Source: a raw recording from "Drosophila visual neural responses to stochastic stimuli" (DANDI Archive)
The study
The authors image neurons of the motion-detection circuit in the optic lobe of living flies viewing visual stimuli, and alter ion channel expression in single cell types to ask how input timing sets the speed tuning of motion detection. T4 (light edges) and T5 (dark edges) are direction-selective; T4 receives excitation from Mi1 and Tm3 and inhibition from Mi4 and CT1.

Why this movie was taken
One recording of many across manipulated and control flies, not chosen for what it shows, so possibly uneventful. This female has Mi4 synapses blocked by tetanus toxin (T4T5_GC6f_Mi4_TNT). T4 and T5 carry GCaMP6f, brighter when calcium rises; two-photon, 930 nm. Left: fluorescence, fixed contrast. Right: dF/F against each pixel's 25th percentile in the clip, black -28.7%, white +212.2%, dim pixels damped. The clip covers 0-59.69 s, 195 frames, each averaging 4 raw frames (about 0.31 s), so faster events are blurred; it is the first 780 of 12762 raw frames. Times assume 13 Hz (the series header says 3 Hz, taken as an error). Stimulus content and times are not stored; scale unknown. Already motion-corrected, so black margins and jumps may occur; bleaching uncorrected. Stripes or uniform flicker are probably stray stimulus light.

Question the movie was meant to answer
With Mi4 output blocked, does T4/T5 calcium change during the session, where and when?

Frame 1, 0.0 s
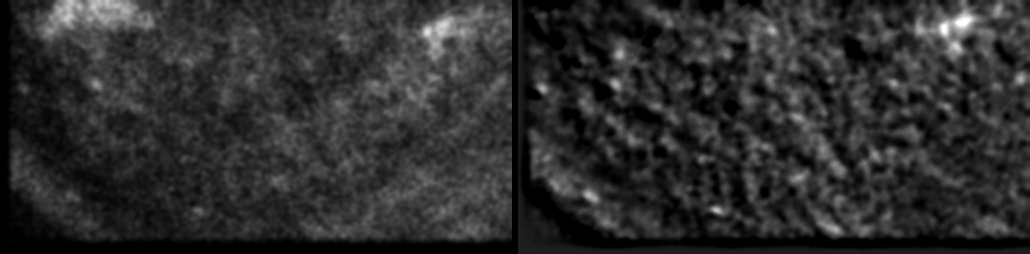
T4 and T5 are the first strongly direction-selective neurons in the fly's motion pathway, T4 signalling moving light edges and T5 dark ones. Other work shows that T4 dendrites in the medulla and T5 dendrites in the lobula combine inputs with different delays from neighbouring points in visual space, and their axons carry the result to four lobula plate layers, one per direction. Mi4 normally gives T4 delayed GABAergic inhibition on one side of its receptive field. Here tetanus toxin cleaves synaptobrevin in Mi4 and blocks its vesicle release, while Mi1 and Tm3 excitation and CT1 inhibition stay in place, so the recording probes how T4 behaves without that one input. T5 does not depend on Mi4 in the same way.

Most of the labelled neuropil sits at low calcium now, with dim GCaMP6f and a fine dF/F speckle that is probably photon noise. One small cluster of processes is well above its own baseline, bright in both views. The other bright patch barely rises in dF/F, so it more likely holds dense processes or more indicator than active ones. A curved band at the opposite border is faintly raised, perhaps a neuropil layer. Whether a stimulus, spontaneous activity or a small focus shift lifted the cluster cannot be told from one frame.

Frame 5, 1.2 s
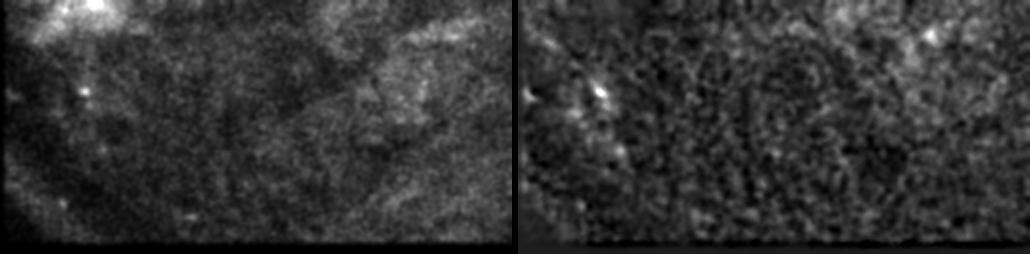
A few T4/T5 processes beside the dense patch are filling with calcium, and the rise stays local instead of spreading through the neuropil. The main punctum is near baseline in the first frame, roughly doubles in fluorescence by 0.3 s and stays high to 0.9 s, with weaker spots and haze beside it; at 1.2 s it is still about three quarters above baseline. Tissue position barely changes from 0.3 to 0.9 s, so calcium held in a bouton, branch or short neurite is the best explanation.

The cluster that was high at first loses most of its signal by 0.3 s. GCaMP6f can decay nearly that fast, but the first frame is displaced relative to the rest, so my reading of that cluster, and of the faintly raised band, as active is less secure.

At 1.2 s the opposite neuropil rises modestly and diffusely around one brighter spot. That may be the start of a response in several T4/T5 processes, but the tissue has shifted sideways again, and nothing links it to Mi4 silencing.

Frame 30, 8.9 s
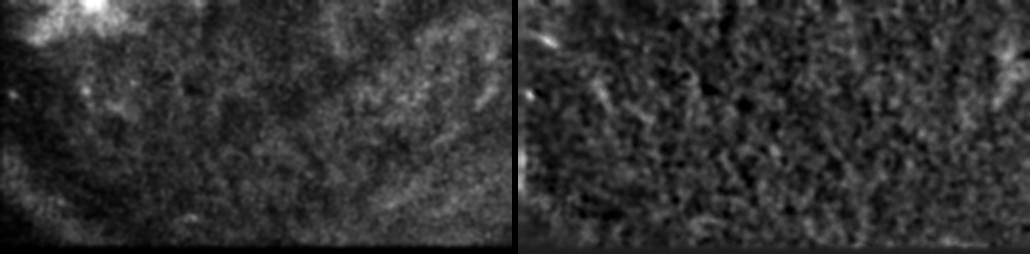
T4 and T5 stay near resting calcium for most of these eight seconds, then a group of processes at the outer border of the far half fires briefly. The punctum beside the dense patch fades by about 1.8 s, and the diffuse rise in the opposite neuropil is near baseline by 2.5 s. That neuropil lifts weakly again at 3.7 s, then is quiet from 4.9 to 7.7 s.

At 8.0 s a compact cluster appears at the far border. It reaches about 150% above baseline at 8.3 to 8.6 s, with a single punctum inside it at 8.3 s and a tail running along the border, and at 8.9 s only a short elongated band is left, at roughly 60%. The tissue occupies the same position at 8.0 and 8.6 s, and larger shifts light nothing there, so calcium entering a few neighbouring T4/T5 processes, perhaps as an edge reaches their receptive fields, is the likeliest cause. The punctum's faint return beside the dense patch is too weak to interpret.

Losing Mi4's GABA release has not left this neuropil visibly locked in high calcium, but this movie alone says little about motion tuning.

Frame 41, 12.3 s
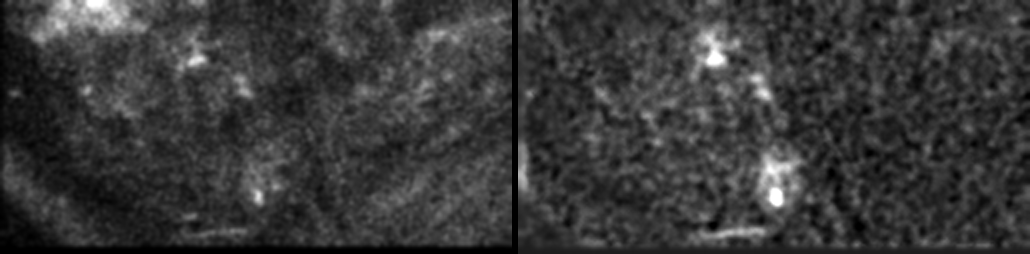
Several T4/T5 groups now rise well above resting calcium together, the broadest response so far. The last trace of the far-border group is mostly gone by 9.5 s, and the neuropil stays near baseline until a weak patch at 11.7 s. One bright core appears beside the dense patch at 12.0 s. By 12.3 s it has grown into a cluster about 120% above baseline, joined by a second compact cluster toward the border, a pair of spots between them and a thin process along the border. The far half stays at baseline in dF/F.

Bright cores with softer halos fit calcium entering a few terminals or dendritic arbors, perhaps as an edge drives neighbouring columns, though cell type and compartment are unknown. The dense patch, far layers and border band all keep their usual appearance, which argues against a focus change. A diffuse background, similar in dark and bright tissue, has also climbed since about 8 s and is probably stimulus light, so the screen may be brightening as these cells respond.

Silencing Mi4 leaves these neurons able to rest, but nothing here ties the rise to its loss.

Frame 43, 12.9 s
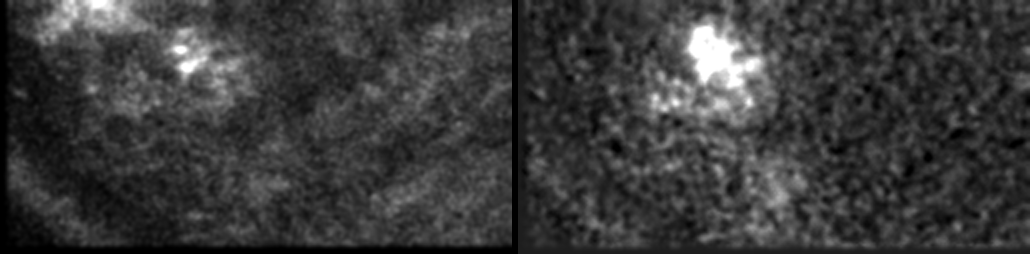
Calcium is now building in one group of T4/T5 processes while another group falls, so the two clusters of 12.3 s were not one shared response. In the cluster next to the dense patch, the single core becomes a branched profile with a separate punctum at 12.6 s. By 12.9 s it is a broad patch about 270% above baseline, with weaker spots and diffuse signal beside it. The distant cluster fades to a faint haze, and the far half stays at baseline.

The growth over two averaged frames probably reflects calcium rising in more neighbouring terminals or dendrites. An edge crossing retinotopically ordered columns could recruit one group as another decays. Stray light would not produce these opposite changes, and the dense patch, far layers and border band keep their usual appearance throughout, so tissue tilting through focus is unlikely.

The thin border process loses about half its signal by 12.6 s while the tissue stays in place, so it too was probably calcium in a neurite, cleared quickly. Mi4's contribution remains untestable here.

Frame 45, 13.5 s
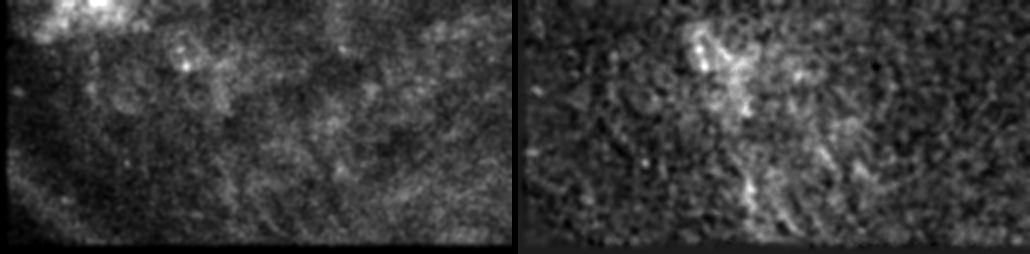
Calcium is now falling in the T4/T5 processes beside the dense patch, while a weaker rise moves on into the neuropil across from them. The broad patch of 12.9 s breaks into separate lobes by 13.2 s, and by 13.5 s two puncta, a thin oblique process and a faint trail carry most of what remains. Losing more than half the signal in about 0.6 s fits calcium being cleared as GCaMP6f unbinds it; the last spots may be terminals or branches that filled most.

At 13.2 s the haze near the former distant cluster becomes several streaks. By 13.5 s these have weakened, fainter streaks appear farther out, and the middle neuropil reaches its highest level of the episode. The centre of the active tissue has shifted toward the far half by about a tenth of the field since 12.9 s. That order suggests activity passing between neighbouring columns, as an edge moving across the eye would produce, though the first two clusters lit almost together. Fine outlines in the far layers change at 13.5 s, so a small focus shift may contribute. Blocking Mi4 output has not prevented rapid recovery here.

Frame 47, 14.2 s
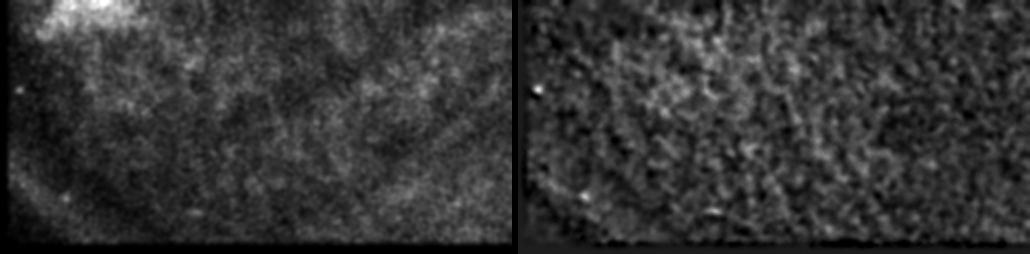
The T4/T5 response makes its last step toward the far half and then recovers, ending most of the activity that became clear at 12.0 s. Beside the dense patch the two puncta and oblique process lose most of their dF/F by 13.8 s, leaving a diffuse haze, while the inner edge of the far half reaches its own modest peak in the same frame. Recruitment of columns one after another, each cleared within about a second, would give this order.

At 14.2 s the haze is still above baseline, by roughly 60% in the region that was brightest, though it no longer shows compact structure. Slow removal of residual calcium from many fine branches would explain it, and a dim spot persists in fluorescence close to one punctum. Tissue displacement in this frame, together with diffuse stimulus light, makes the level approximate.

Two tiny margin spots brighten at 14.2 s; one has a dark rim, which suggests displacement more than new calcium entry. The strong phase lasted about two seconds, so blocking Mi4 release has not left these processes persistently active.

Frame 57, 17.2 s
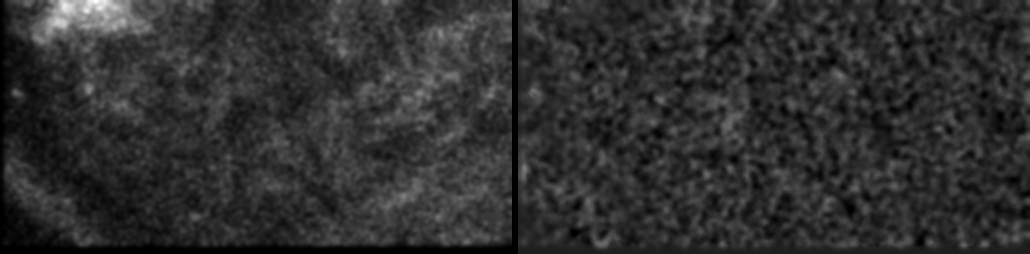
The T4 and T5 processes finish returning to resting calcium and then stay there. The haze beside the dense patch declines slowly, to about 40% above baseline at 14.8 s and about 20% at 15.1 s, and is gone by about 15.7 s; no cluster, streak or layer rises clearly from then to 17.2 s. This tail is slower than the first fall, which suggests residual calcium leaving many fine branches. The fluorescence still shows the dense patch and the far layers, so labelled neuropil remains in view without a detectable response.

The two margin spots come and go, strong at 14.2, 15.1 and 15.7 s and weak or absent by 17.2 s. They are strongest when the corrected image sits most displaced, which supports movement rather than calcium entry.

With Mi4 release blocked, these neurons do not show sustained or rebound activity after the episode. Either no effective edge crossed their receptive fields or any response was too small or sparse to detect; without stimulus times, this rest cannot be credited to the remaining CT1 inhibition.

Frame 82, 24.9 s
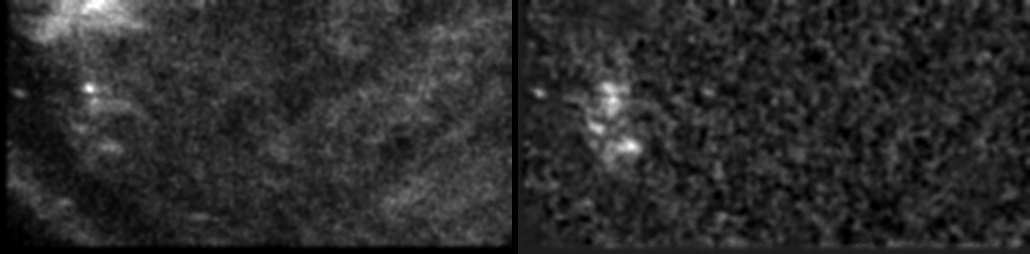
A small group of T4/T5 processes beside the dense patch is filling with calcium again after a long rest. Most of the neuropil is quiet from 17.2 to 22.5 s, apart from a weak, ring-like rise of about 40% in the far half at 20.0 to 20.3 s. The widespread texture at 18.5 s accompanies a displaced image, so it is probably movement. Two weak puncta appear at 23.7 s and grow steadily; by 24.9 s they are 110 to 125% above baseline in both views, with a thin curved process and a haze between them.

The growth continues over five frames while the tissue moves little, which favours calcium entry. The far half stays at baseline.

These are the processes beside the dense patch that were high from 0.3 to 1.5 s, not the larger group of 12.9 s, which lies farther into the neuropil and stays silent now. Diffuse background light is falling over these seconds, so these cells may answer a darkening stimulus, as T5 would, although cell type is not shown. With Mi4 release blocked, the neurons can rest and reactivate locally; Mi4's own role remains open.

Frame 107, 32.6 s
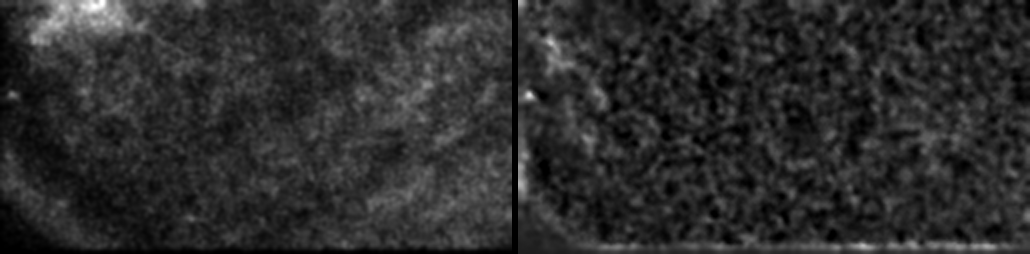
The T4/T5 processes beside the dense patch hold raised calcium for more than two seconds, then return to rest. The upper puncta peak at 24.9 s, dip and rise again at 25.8 s, so calcium entered at least twice; the elongated process below them peaks once, near 25.2 s, and decays over about three seconds. Their different time courses suggest more than one neuron or compartment. By 27.4 s mainly the elongated process is still raised, and by 28.9 s the cluster is near the speckle level.

As the cluster falls, a thin, slightly bent process at the inner part of the far half begins to light at 27.1 s, roughly doubles by 27.4 s in both fluorescence and dF/F, and is gone by 28.9 s. With the dense patch in place, this is probably calcium in one neurite or a few aligned branches, separate from the far-border group of 8.3 s.

The rises at 32.6 s along the dense patch's edge, margin spot and image borders accompany a sideways shift, so movement explains them better than renewed activity. Full recovery is again possible with Mi4 silenced.

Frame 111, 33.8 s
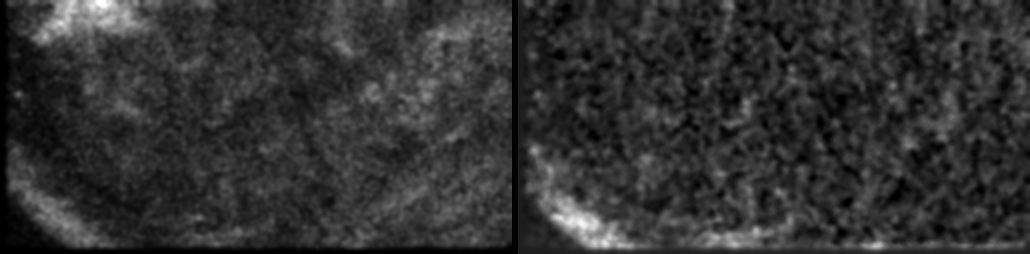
Calcium is probably rising along the curved band that borders the neuropil, the first time this layer responds. The band is near baseline at 32.6 s, then climbs through 33.2 and 33.5 s until at 33.8 s its core is about 85% brighter than usual, in both fluorescence and dF/F. The tissue does shift sideways between 32.9 and 33.2 s, but that shift returns it to its usual position, and larger displacements elsewhere in the recording so far raise the band's core only slightly. The dense patch, far layers and margin keep their normal appearance, so a change of depth is unlikely.

A thin strip along the adjoining border rises with it and levels off by 33.8 s; the same strip lit at 12.3 s. A band filling along its length over about a second fits many neighbouring T4/T5 processes responding together, perhaps a layer of dendrites or terminals, though the anatomy is not resolved. Diffuse background light climbs in the same second, so a brightening stimulus is a likely trigger. The rises along the dense patch's edge at 32.6 s vanish with the shift, supporting movement there. Most of the neuropil stays near rest with Mi4 silenced.

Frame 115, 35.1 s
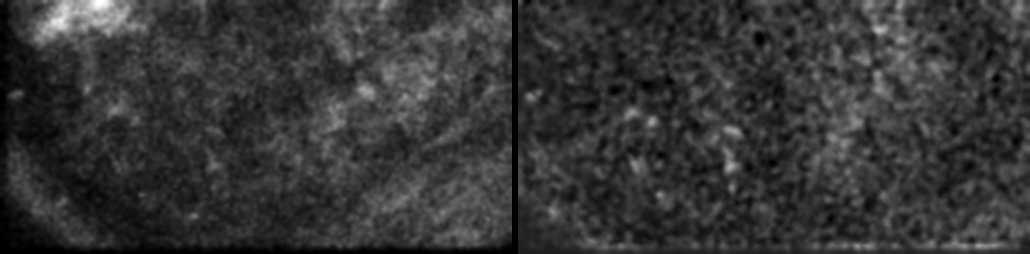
The curved border band returns to near baseline while a few small T4/T5 processes inside the neuropil rise weakly. The band declines smoothly from 33.8 s, is below two thirds of its peak by 34.5 s and is nearly level with the speckle at 35.1 s, and the adjoining strip fades sooner. The dense patch and far layers hold their appearance through 34.5 s, so calcium being cleared from many processes over about a second explains the fall better than tissue settling in depth.

As the band falls, puncta beside it, on the dense-patch side, take over: one appears at 34.2 s, strengthens by 34.5 s and stays through 35.1 s, with others joining from 34.8 s. Their persistence makes noise unlikely; they may be terminals or branches taking in calcium, although the tissue is displaced at 34.8 s, so movement contributes to that frame. Band first, neighbouring puncta next, could be one group of columns handing over to another.

At 35.1 s the far half lifts diffusely in fluorescence and dF/F. This may begin a broader response; one frame cannot decide, nor implicate Mi4 loss.

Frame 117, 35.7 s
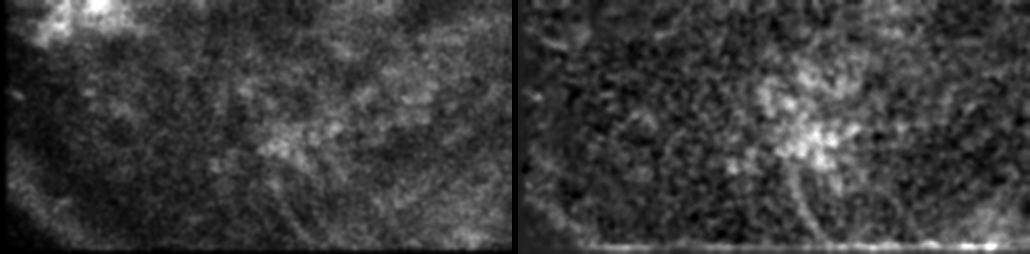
Calcium is now rising across a group of T4/T5 processes in the middle of the neuropil, the broadest rise there so far, and it follows on from the far half. The diffuse lift of 35.1 s moves inward: a compact patch with several bright cores appears at the inner edge of that region at 35.4 s, and by 35.7 s it is about 135% above baseline in dF/F, with a second, looser cluster above it. A thin curved process also lights up from the patch toward the border, probably a neurite or small bundle connected to the active arbors, though the connection is not resolved.

Over three averaged frames the centre of this activity shifts step by step toward the dense-patch side. Neighbouring columns recruited in turn, perhaps by a moving edge, would do this, though the path is still short. The earlier puncta nearer the dense patch fade. The dense patch holds almost steady, so a focus change can explain little of the middle rise; the far-corner rise beside the image border is less secure. Mi4's part remains untested.

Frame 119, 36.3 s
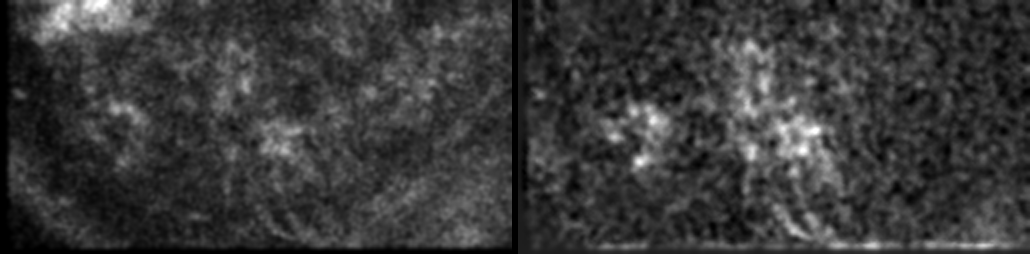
Calcium is now high in two separate groups of T4/T5 processes, one in the middle of the neuropil and one nearer the dense patch. The second was weak at 35.7 s, becomes an open ring of puncta by 36.0 s and keeps that form at 36.3 s. Rising in fluorescence and dF/F while the dense patch holds nearly still, it is probably calcium filling several terminals or branches. It lies among the puncta of 34.5 to 34.8 s, close to but not on the processes that were active at 24.9 s, which stay near baseline.

The middle group stays near its peak through 36.0 s, then its far side fades to baseline while a strip of spots on its dense-patch side strengthens. Its centre has moved the same way in every frame since 35.1 s, so activity in the middle neuropil is travelling from the far half toward the dense patch, opposite to 13.2 to 13.8 s. An edge recruiting one set of columns as another recovers fits this. The ring lights ahead of that front, so it may belong to other cells or another subtype.

The curved process of 35.7 s resolves into several parallel strands, favouring a bundle of neurites over a single one. Mi4's role stays untested.

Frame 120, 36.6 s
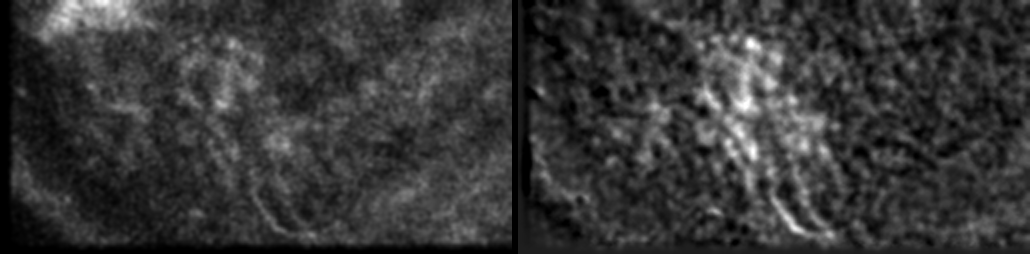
Calcium now appears high along whole T4/T5 processes, from a branched arbor in the middle of the neuropil through to the neurites leading to the border. The strip of spots on the dense-patch side of the middle group becomes a broad arbor with several bright cores, about 100% above baseline, as activity takes another step away from the far half. This is part of the tissue that filled at 12.9 to 13.2 s, so the same columns have probably been driven twice, now approached from the other side. From the arbor, oblique streaks run toward the border, where two parallel curved strands sharpen in both fluorescence and dF/F. This strengthens the earlier idea of a neurite bundle connected to the active arbors, perhaps fibres serving neighbouring columns, though continuity is still not fully resolved.

Meanwhile the compact middle patch dims to about half its peak and breaks up, and the ring of puncta nearer the dense patch fades to a weak haze, probably as calcium is cleared. Opposite changes in adjacent groups argue against stray light. The tissue is displaced in this frame, which may exaggerate the strands' edges. The far half stays near baseline, so activity remains local with Mi4 silenced.

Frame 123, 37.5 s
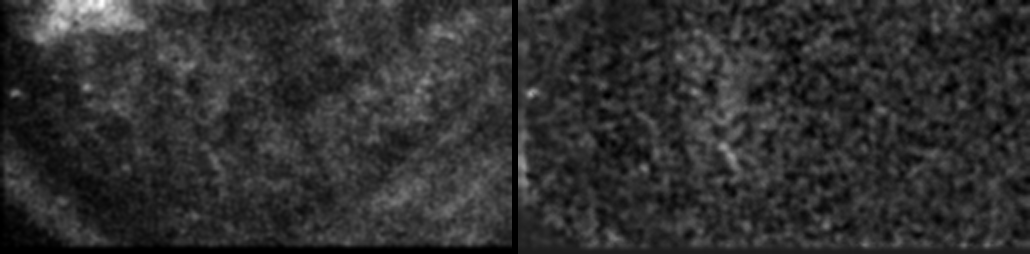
Calcium is being cleared from the T4/T5 arbor and its neurites, ending the broadest episode so far. The parallel strands near the border go first: by 36.9 s they are weaker, broken streaks, while the arbor is still at its peak and its dense-patch edge is brighter than before. By 37.2 s the arbor is mostly diffuse haze, with bright spots at its border-side end, and by 37.5 s a short oblique process and a faint haze are nearly all that is left.

The arbor's dense-patch side is thus the last to fill, completing a passage that began in the far half at 35.1 s and covered about a quarter of the field in two seconds. Strands tied to columns reached earlier would naturally recover earlier; thin neurites, with more membrane per volume, could also extrude calcium faster. The image is most displaced at 36.9 s and back in place by 37.5 s, so the exact sharpness of the strands is unreliable, but the arbor has faded in fluorescence too, which supports real recovery.

These processes again recover promptly, within about a second of their own peak, with Mi4 release blocked.

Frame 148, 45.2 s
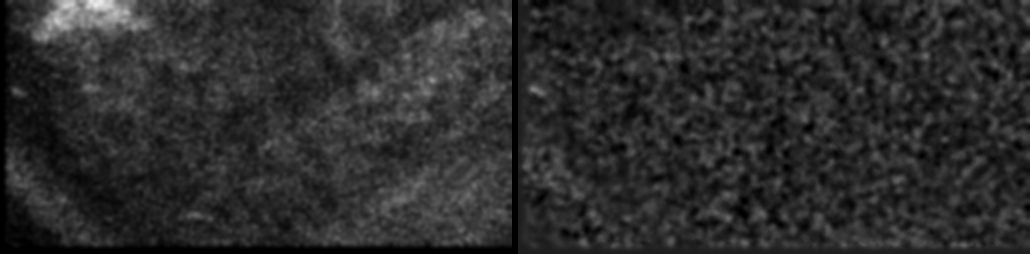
The T4 and T5 processes complete their recovery and then rest for most of these eight seconds. The arbor's haze and the short oblique process, both still raised at 37.5 s, are gone by 38.8 s, and the far half stays at baseline. One faint flurry follows: an arc of weak puncta beside the dense patch at 40.3 to 40.6 s, then a thin diffuse line through the former arbor at 40.9 s, about 30% above baseline, fading by 41.5 s. The same columns may be receiving a weak second drive, or a few branches may be active on their own. The bright edge strip at 38.8 s accompanies a sideways shift, so it is not activity.

The diffuse background light stays high until about 44 s without driving a strong response. T4 and T5 are known to answer moving edges, so silence under steady light is expected even in a healthy circuit.

With Mi4 release blocked, activity therefore comes in separate local bouts with long rests between them. Whether those rests reflect the stimulus, the cells or the remaining inhibition cannot be told without stimulus times.

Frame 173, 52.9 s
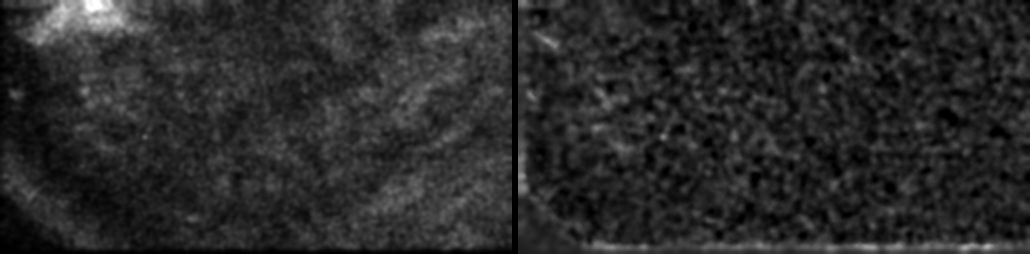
A small group of T4/T5 processes beside the dense patch fills with calcium again, then recovers. The neuropil rests through 48.9 s. A single faint spot appears at 49.2 s; two puncta, a diffuse band and a very bright elongated process then rise steeply between 49.5 and 50.2 s in both dF/F and fluorescence. The rise starts while the tissue is in its usual place, and a similar displacement at 46.5 s lit no such cluster, so calcium entry is the best explanation.

By 51.7 s the band and puncta have largely faded while the elongated process, which peaked at about 230% near 51.1 s, stays above 100%. It probably received more or later calcium, or clears it more slowly. Only weak traces remain at 52.9 s, when the border strips reflect movement.

These are the processes that fired at 24.9 s, and the upper punctum also at 0.6 s, so they recur about every 25 s; the groups of 12.9 and 36.6 s lie elsewhere and stay silent here. Diffuse background light was again falling over the preceding seconds, as it was near 24.9 s. A repeating darkening stimulus is therefore a likely cause, and T5 would be the expected responder, though neither is recorded. Mi4's part is untested.

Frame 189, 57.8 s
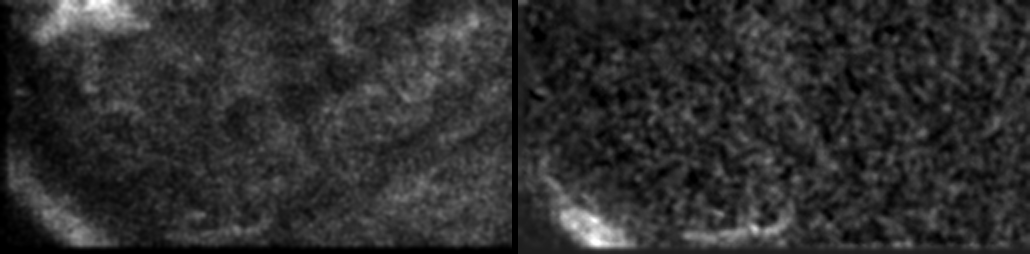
A branched T4/T5 process in the far half fills with calcium and recovers, and the curved border band then responds again. Weak spots beside the dense patch flicker until about 54.5 s, then that neighbourhood rests. By 56.0 s a compact head and a thin, bent branch are clearly raised in both fluorescence and dF/F. The head peaks at about 130% at 56.6 s, stays high at 56.9 s while the branch weakens, and is mostly recovered by 57.8 s. The tissue holds nearly still from 56.3 to 56.9 s, so this is probably calcium in one neuron or a few neighbours. The branch may clear calcium faster, having more membrane per volume.

The border band is already brightening at 57.5 s, with the tissue in its usual place, and at 57.8 s a thin strand beside it is bright too. The dense patch and far layers look normal, so calcium filling this layer explains the change better than movement. The same band and strip rose together at 33.2 to 33.8 s, about 24 s earlier, and diffuse background light climbs on both occasions. A repeated brightening stimulus is therefore likely to drive them. Mi4's contribution remains untested.

